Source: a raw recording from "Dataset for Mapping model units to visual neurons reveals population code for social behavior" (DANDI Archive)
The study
The authors ask how the types of lobula columnar (LC) neuron, which carry visual signals from the fruit fly's optic lobe to its central brain, together encode the sight of a female and guide male courtship. They combine silencing of LC types, a neural network model and calcium imaging.

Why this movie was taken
It is one of many recordings made to measure visual responses of five LC types (LC6, LC11, LC12, LC15, LC17); the file does not say which type this is. A head-fixed male (4-7 days old) on an air-supported ball saw moving spots and an animated female on a screen to his right; stimulus identities and times are not recorded. The right-hemisphere optic glomerulus, the massed LC axon terminals, was imaged in one two-photon plane with GCaMP6f (brighter when calcium rises). Left: fluorescence, fixed contrast. Right: smoothed rise above each pixel's 25th percentile in this clip. The clip is a 59.7 s excerpt from late in the session, 200 frames 0.3 s apart, each averaging 15 raw frames. Sideways motion was corrected; movement in depth and bleaching were not. Speckle is photon noise. Scale unknown; the picture may be rotated or mirrored.

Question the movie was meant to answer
Does calcium in these terminals change during the visual session, and if so when, where and by how much?

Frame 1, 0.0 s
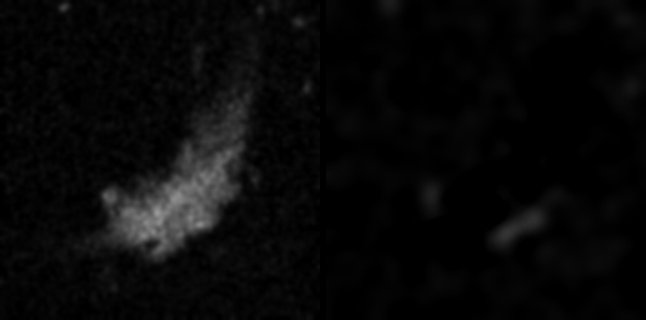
The LC axon terminals in this optic glomerulus are close to their resting calcium level. GCaMP6f's baseline glow fills the packed terminals, but the map of rises is nearly dark, with only a faint strip along one margin of the glomerulus and a fainter spot near its blunt end. The strip could be weak local activity in a few axons or a slight shift of that edge in depth, and one frame cannot separate these.

Each LC neuron spreads its dendrites in the lobula, where it samples a small part of the visual field, and sends an axon to the central brain. Axons of one type converge here, so the bright mass pools many cells, and the dimmer, tapering arm is probably the axon bundle joining it. From other work, LC cells are mostly cholinergic and respond to features such as small moving objects or looming. When they depolarise, calcium enters the terminals through voltage-gated channels, driving transmitter release onto central neurons and brightening GCaMP6f.

The experiment asks whether spots or an animated female raise terminal calcium in this male, and whether the rise is shared or local. A broad rise would suggest many axons recruited together; a patch would suggest a subset.

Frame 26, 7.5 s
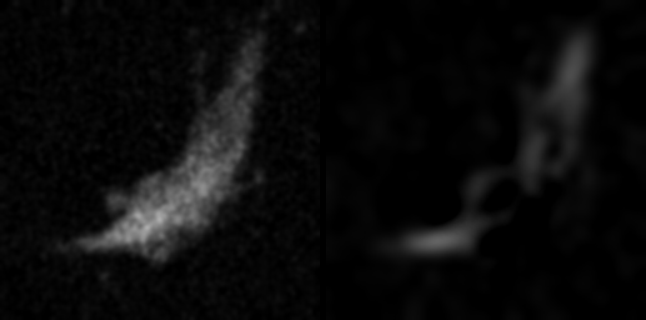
The terminals probably did not become broadly more active here; the brain more likely shifted in depth in short bouts, so the imaging plane cut the glomerulus and its axons at a different level. The GCaMP6f signal starts to rise at 1.2 s in the arm and in a thin process drawn out from the blunt end, peaks at 1.5-1.8 s and nearly returns to baseline by 5.1 s. It rises again at 6.0-6.3 s, falls back, and rises a third time at 7.5 s. The rise sits in these two extensions and along margins, while the packed core barely brightens, the knob near the blunt end dims and the margin that was raised at 0.0 s retreats. Calcium entry should brighten terminals in place, without redrawing the outline. Walking or other body movements could push the brain this way, though the fly's behaviour is not shown.

The strip at 0.0 s now looks more like a depth shift than local activity. The empty background darkens slowly from 2.4 s and recovers by 4.5 s, with no hot spots in the boutons. That tissue-free signal is not LC calcium; it may be stray light from a darkening screen or a recording offset. Some axonal calcium could still be mixed in, but nothing yet shows a clear visual response.

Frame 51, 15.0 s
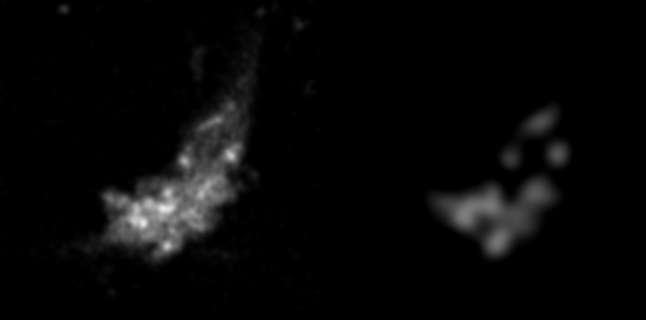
The LC terminals now show their first strong calcium response in this clip, after a weak forerunner. Depth movement comes first: the process and arm rise mildly near 9.6 s, then at 12.0 s the brain makes its largest excursion so far, the core dims and the knob nearly vanishes. By 12.6 s the tissue is back. At 13.2 s GCaMP6f rises briefly in the blunt-end boutons, knob and marginal line, by roughly 20-40%, while the arm and process stay at rest. This favours a short, weak burst over movement. It fades by 13.8 s.

At 15.0 s puncta brighten abruptly across the packed core, at a few isolated spots where the arm begins, and along a short thin neurite there, within almost the same outline. They are probably boutons where axon spikes have opened calcium channels. Their patchiness suggests that some axons are far more active than others, but it need not mark a stimulus position, because LC axons generally show no detectable visual map within their glomeruli (PMC5293491).

The empty background and the arm darken together from 14.4 s, so this is not inhibition. Similar dips of about two seconds occur in other recordings of this dataset, in several of them together with an LC response. They could be stray light from a darkening screen, which would make a dark stimulus the likely cause, but a recording offset is possible. The loss is small beside the bouton rise.

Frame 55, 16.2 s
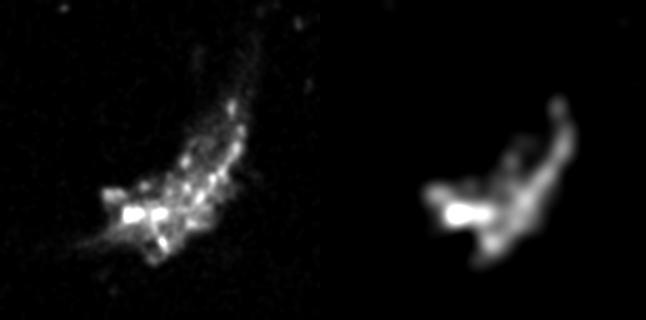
The calcium response is growing and concentrating in a subset of LC axons. One group of boutons near the blunt end jumps almost to the top of the display range by 15.3 s; a neighbouring group, the knob beside them and a beaded line of puncta along one margin climb more slowly, through 16.2 s. The line runs from the start of the arm into the core and is probably one or a few axons with boutons strung along them. GCaMP6f reports single bursts within a few hundred milliseconds, so this stepwise recruitment over more than a second suggests continuing drive that reaches more axons, rather than one brief volley.

Several puncta brighten where they already were at 15.0 s within a similar outline, which strengthens the case for calcium entry. Some early spots fade as others take over, such as the short neurite at the start of the arm, so the most active axons may be changing as the stimulus changes; a small depth shift could contribute. The empty background stays dark through 16.2 s, so the event that dimmed it is still going on while the axons are driven.

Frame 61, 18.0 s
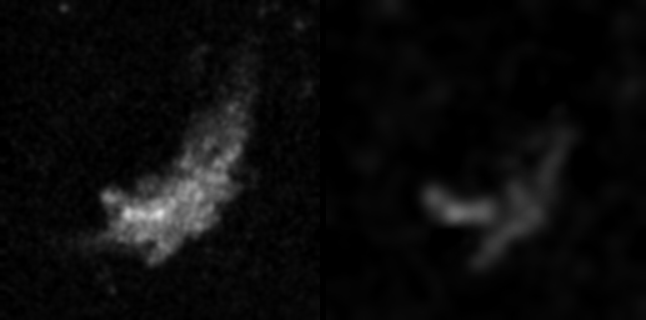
The driven LC axons hold their calcium high for about another second, then return a good part of the way to rest, so the episode has both a beginning and an end. The blunt-end boutons, knob and beaded line stay bright until about 17.1 s, which supports the earlier idea of continuing drive. The empty background has already recovered by 16.5 s, so the response outlasts the event that dimmed it by more than half a second. The lower lobe and blunt end ease slightly at 17.4 s, the line follows by 17.7 s, and everything drops steeply between 17.7 and 18.0 s. At 18.0 s the blunt-end boutons still keep about 40% of their rise and the knob and line about a quarter.

Firing has probably slowed or stopped: calcium channels close, pumps and buffers clear the calcium, and GCaMP6f releases it, which can take a few hundred milliseconds. The sites pass half of their rise within a frame or so of each other, so most axons probably lose their drive nearly together. The puncta sink into the diffuse resting glow inside much the same outline, which favours calcium decay over a depth shift. The end of a stimulus could explain this, but so could adaptation.

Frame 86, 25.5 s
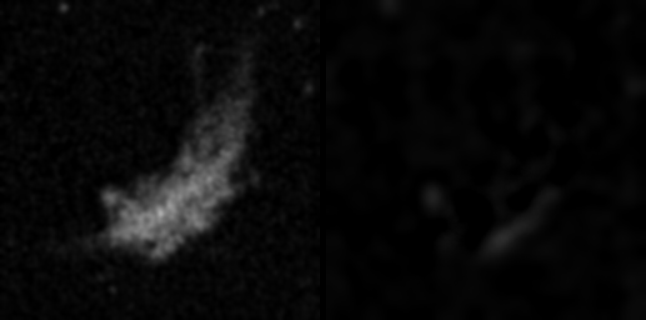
The driven LC axons finish returning to rest and are not strongly recruited again. The blunt-end boutons, still well raised at 18.0 s, lose nearly all of that rise by 18.6 s and sink into the even resting glow of the core. GCaMP6f would show a new burst within a few hundred milliseconds, so the flat core suggests that strong drive is absent for the rest of this interval. The stimulus may have ended or no longer suit this LC type, or the axons may have adapted; without stimulus times these cannot be separated. At 23.7 s the knob and the blunt end beside it brighten by about a fifth for a single frame, without the arm or process. A weak burst in a few axons is possible, but it is close to the noise.

A weak rise still comes and goes along one margin and at the knob. It is too long-lived to be leftover calcium from the episode, and it resembles the 0.0 s pattern, so the edge is probably shifting in depth, though weak activity in a few axons is possible. From about 19.8 to 21.3 s the blunt-end process and the arm rise faintly together, which again suggests a small brain movement. Some of the marginal rise at 18.0 s may therefore have been movement too.

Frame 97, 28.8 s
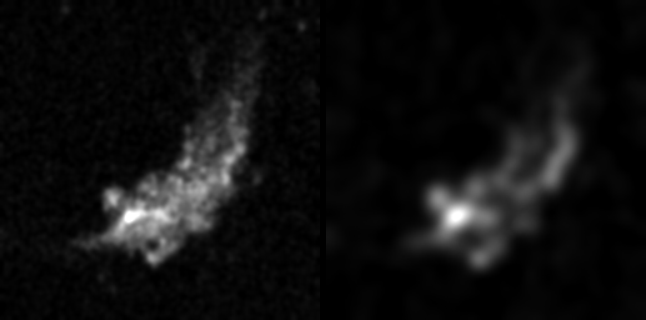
A second calcium episode has begun in the LC terminals. The core stays near rest through 28.2 s; GCaMP6f starts to rise at 28.5 s and by 28.8 s it is strong in the blunt-end boutons, the knob, puncta across the core and a beaded line along the margin where the arm begins. The blunt end rises about as fast as it did at 15.0-15.3 s, but this time the knob and the line climb with it instead of lagging. Many axons probably started firing almost together, opening calcium channels in their boutons.

The strongest rise returns to about the same blunt-end site as at 16-17 s, so some of the same axons may have been driven again, perhaps by a similar stimulus, although the neighbouring bouton group joins less strongly. At least some axons there can still respond, so lasting adaptation is a less likely reason for the quiet period, though recovery during it remains possible. The empty background does not dim this time, so whatever darkened it is not needed for a response.

Some brain movement accompanies the response: the blunt-end process sharpens and the outer arm brightens. Movement alone would poorly explain such bright puncta within the core, but it makes the rise in the process and at the edges harder to interpret.

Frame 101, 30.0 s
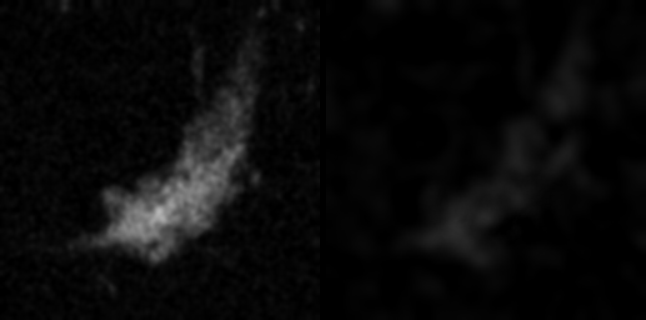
The second calcium episode peaks and collapses within about a second, so the LC axons probably received a short, strong drive that stopped abruptly. The blunt-end boutons peak at 29.1 s, at the top of the display range, when the knob and beaded lines along both margins near the start of the arm are also brightest. All fall at 29.4 s and lose most of their rise by 29.7 s; at 30.0 s the core is back to a diffuse resting glow. This fall is fast but plausible for GCaMP6f if firing ends and calcium is cleared, and the steep part is much like the end of the first episode. The first episode stayed high longer, so the drive was probably briefer this time, whether because of the stimulus or adaptation.

Movement overlaps the decay. The blunt-end process and outer arm are strongest at 29.4 s, after the boutons peak, resembling the paired rise at 7.5 s, and they are still slightly raised at 30.0 s. The knob, which dims whenever the brain shifts this way, is back to rest by 29.7 s, before the blunt-end boutons. A depth change may therefore have hastened the apparent fall, at least there.

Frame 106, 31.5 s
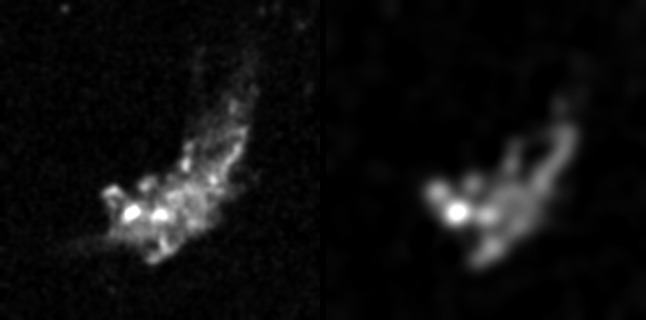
A third calcium episode starts in the LC terminals less than two seconds after the second collapsed, so these axons recover quickly or were never deeply adapted. The core is near rest at 30.3 s. GCaMP6f then rises modestly at 30.6 s, by about 25-30%, in the blunt end, knob, lower lobe and one margin. The blunt end and knob hold roughly that level through 31.2 s while other parts ease. The process and arm barely change then, so a weak, continuing drive is likelier than movement. By 31.5 s the signal jumps: two bouton groups there reach the top of the display range, with the knob, lower lobe and beaded lines along both margins also bright.

The strongest rise again sits at about the same blunt-end site, so the same axons are probably being driven repeatedly, perhaps by a recurring stimulus. The pattern is close to that of the first episode. The blunt-end process and outer arm dim slightly instead of rising together as at 7.5 s, and the empty background is steady. Calcium entry therefore best explains the puncta.

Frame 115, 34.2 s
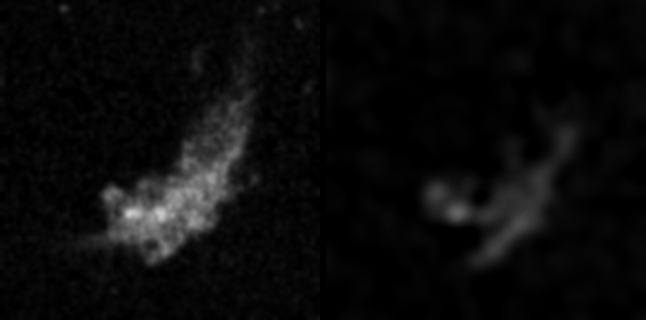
The third calcium episode lasts longer than the second and comes in two waves, so the LC axons were probably driven, briefly released, then driven harder. GCaMP6f stays high in the blunt-end boutons at 31.8 s, dips but does not reach rest at 32.4 s, then climbs to a stronger, broader peak at 33.0-33.3 s. The knob, lower lobe and beaded lines along both margins dip and recover together, in the same places; in the knob the second peak is about half as large again as the first. This suggests a shared change in visual input, such as a moving object pausing or altering its path, although the stimulus is unknown. A larger second wave also argues against steady adaptation.

The drive probably weakens after 33.3 s: the signal eases at 33.6 s, is still bright at 33.9 s, and drops steeply to about a fifth to a third of its peak by 34.2 s, most clearly left in the blunt-end boutons and knob, as after the first episode. The empty background and the process stay steady throughout, so neither a shift in recording scale nor a depth change explains the waves. Only clipping at the display limit hides their true height in the brightest boutons.

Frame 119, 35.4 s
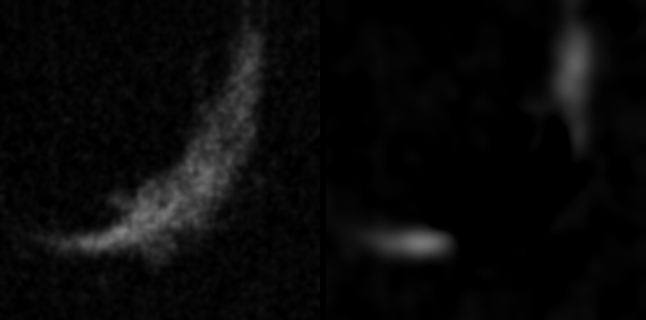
The LC terminals first finish clearing calcium from the third episode, then the brain moves in depth and carries many of them out of the imaging plane. GCaMP6f in the blunt-end boutons, knob and margins fades almost to rest by 34.8 s, with no new wave. The blunt-end process and arm start to rise at 35.1 s and jump by 35.4 s, while the core dims below baseline, the knob nearly vanishes and the lumpy glomerulus becomes a smooth crescent.

Inhibition could lower resting calcium, but it would not erase the knob or redraw the outline within 0.6 s. The plane probably now cuts a neighbouring level, where the arm and process form one continuous band, perhaps of axons with fewer large boutons. This is the pattern of 7.5 s, only stronger, which supports movement there too. A body movement is a likely cause, but unseen. Bouton activity cannot be judged until the tissue returns.

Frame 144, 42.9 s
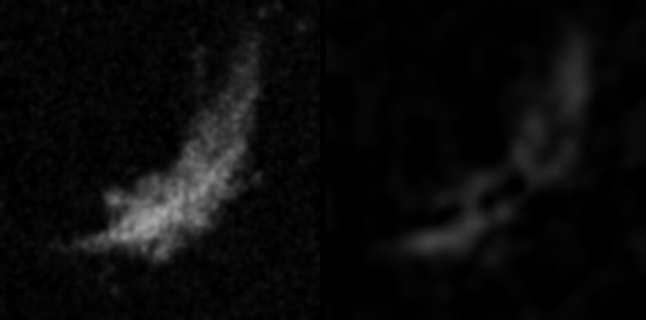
The brain keeps shifting in depth while the LC terminals show no new calcium episode. The tissue is mostly back in plane at 36.6 s, when the knob and lumpy margin reappear. It then makes the deepest excursion yet: at 37.2-37.5 s the bouton-rich level leaves the plane almost entirely, the blunt end drops to a fraction of its resting glow, and only a thin continuous band of process and arm remains. It partly recovers at 37.8 s, shifts again near 38.1 and 39.0 s, returns by 39.6-40.5 s and has partly shifted again by 42.9 s. Each time the process and arm brighten, the knob shrinks or fades. This graded, reversible exchange supports the 35.4 s reading of movement rather than inhibition. Repeated body movements, such as walking or proboscis extension, are possible causes, but the fly is not shown.

From 39.6 to 42.3 s the bouton-rich level is in or close to the plane, and GCaMP6f shows only a faint, diffuse rise, without the blunt-end hot spots of earlier episodes. Strong drive is therefore probably absent then; only activity during the brief out-of-plane moments would be hidden. At 36.6 and 42.9 s, weak streaks cross the core; weak axonal activity may contribute, but they accompany the process and arm, so movement explains them better.

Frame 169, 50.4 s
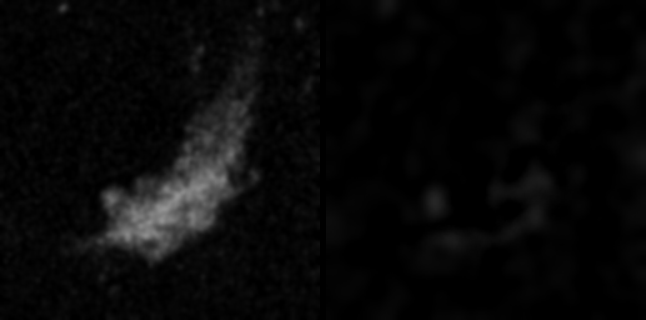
The LC terminals show no new calcium episode, so strong drive is probably absent, as it has been since about 34 s; a brief burst could hide only in the moments when the boutons are out of plane. The clearest tests are 45.0-45.6 and 50.1-50.4 s, when the knob and lumpy outline are well in plane and the arm has faded: the core sits near resting GCaMP6f level, without the blunt-end hot spots.

The brain still shifts in depth, most at 46.2-46.5 s, when the process and arm brighten strongly, the knob nearly vanishes and the core darkens. It is mostly back by 46.8 s, shifts again at 47.7 s, and makes smaller excursions at 48.9 and 49.5 s. In the quiet position a weak rise appears instead along the margin at 45.3 s, and at the margin and knob at 50.4 s, much as at 0.0 s. These opposite patterns probably mark two ends of one movement, which further favours a depth shift for the early strip.

At 49.2 s a small rise sits where the process meets the blunt end. Weak bouton activity is possible, but the arm rises faintly too and the frame falls between two excursions, so movement remains likelier.

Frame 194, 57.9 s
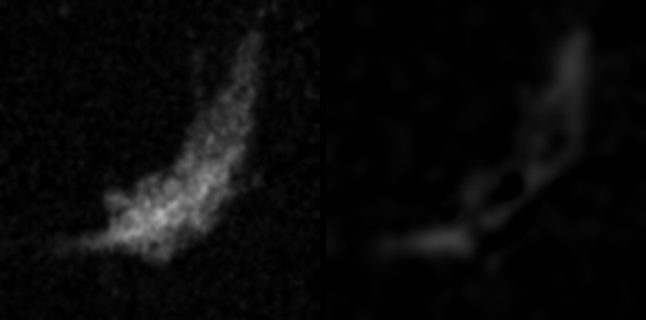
The LC terminals stay near resting calcium, while the brain makes two more large excursions in depth. The first is at 51.9-52.2 s: the knob vanishes, the core falls below baseline, and the process and outer arm brighten strongly. The smaller rise at 51.6 s, where the process meets the blunt end, is its leading edge, which supports movement for the similar spot at 49.2 s. From 52.8 to 55.5 s the knob and lumpy margin are well in plane and GCaMP6f shows only the weak knob and margin rise of the quiet position throughout, so strong drive is probably absent.

At 56.7-57.0 s the brain moves again: the knob goes, the glomerulus becomes a smooth crescent, and the process and outer arm brighten while the core dims. This repeats the 35.4 s pattern. The tissue is back by 57.3-57.6 s, but at 57.9 s the extensions brighten and the knob shrinks slightly once more, so it is starting to slip out of plane again rather than settling.

The faint core streaks at 57.9 s could include weak axonal activity, but they resemble those of earlier partial shifts. The convincing responses therefore remain the three strong episodes between 15 and 34 s and the weak one at 13.2 s.

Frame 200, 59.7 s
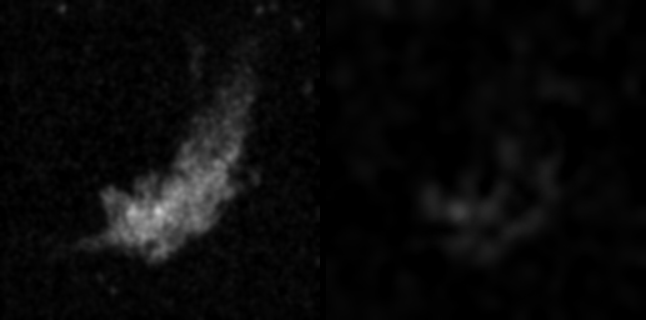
The brain makes one more fast excursion in depth, and as it settles a few LC boutons may begin a weak calcium rise. By 58.2 s the knob has gone and the process and outer arm brighten strongly, continuing the slip that began at 57.9 s; this lasts through 58.5 s. The knob and lumpy outline reappear from 58.8 s and are well in plane by 59.1 s.

By 59.7 s the extensions have faded, but small puncta stand out in the blunt end, near the site of the earlier hot spots, about a quarter brighter than at rest, with faint rises in the core. Unlike the usual quiet pattern, this includes the core, so a few axons may be starting to fire. It is far weaker than the three episodes, however. The knob, which joined every clear response, stays at its usual resting level, and the rise follows directly on movement, so a slightly different depth could also expose brighter boutons. The clip ends before persistence could decide.

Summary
LC neurons turn visual features detected in the lobula into transmitter release in the central brain. When their axons fire, calcium enters the boutons and GCaMP6f brightens. Three strong calcium episodes stand out from a quiet glomerulus. After a weak, brief rise at 13.2 s, the first starts at 15.0 s, recruits more boutons until 16.2 s, holds until about 17.1 s, and is gone by 18.6 s. The second starts at 28.5–28.8 s, peaks at 29.1 s and is nearly gone by 30.0 s. The third begins weakly at 30.6 s, jumps at 31.5 s, dips at 32.4 s, peaks again at 33.0–33.3 s and is mostly gone by 34.5 s. Each is brightest in the blunt-end boutons, with the knob and beaded marginal lines joining. Drive to these axons was therefore probably intermittent, and they could respond again in less than two seconds. Otherwise the main change is brain movement in depth, in bouts between 1.2 and 12 s and repeatedly from 35.4 s, deepest at 37.5 s. A weak bouton rise at 59.7 s is unresolved.

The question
Largely yes. Terminal calcium does change: the clearest times are 16.2–17.1, 29.1, 31.5–31.8 and 32.7–33.6 s, when puncta brighten inside the glomerulus. After 34.8 s no in-plane frame shows such hot spots. The site is answered fairly well: blunt-end boutons most, then the knob, core puncta and beaded margins. Timing is clear to about one 0.3 s frame; only activity while the boutons were out of plane could be missed. Size is partly answered: relative to rest, the whole core rises about 50, 40 and 55% in the three episodes and the knob about 130, 110 and 175%. The blunt-end boutons at least double, but reach the display limit, so their peak is unknown. Movement affects mainly the second episode. In the first, an extra dimming of the background slightly understates the rise. Without stimulus times, a visual cause is likely but unproven.

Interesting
1. The same blunt-end boutons are brightest in all three episodes. A subset of axons may receive stronger drive or have stronger calcium entry. I am fairly sure of the recurrence but unsure of the cause; dense GCaMP6f there could exaggerate the rise, and relative to rest the knob changes at least comparably. Volumetric imaging with a calcium-independent red marker, plus sparse labelling of single LC axons, would test this.

2. The empty background darkens at 2.4–4.2 and 14.4–16.2 s, and the first episode starts within the second dip. Dips of about two seconds recur in the five other recordings examined, several with an LC response. They may be stray light from a darkening screen, perhaps an expanding dark spot, but a recording offset is possible. The later episodes have no dip, and the third dips and recovers together across the glomerulus, so a different moving stimulus, behavioural state or inhibition could be involved. Confidence is high for the dips, low for the cause. Recording screen light and ball movement over repeated trials would decide.

3. Depth excursions come in bouts: before 13 s, slightly during the second episode, and often after 35 s. The male's movement may come and go, but one clip cannot link it to vision, since excursions also precede the responses. Confidence is high for brain movement, low for any link. Red-channel depth tracking with simultaneous body video over many trials would test it.

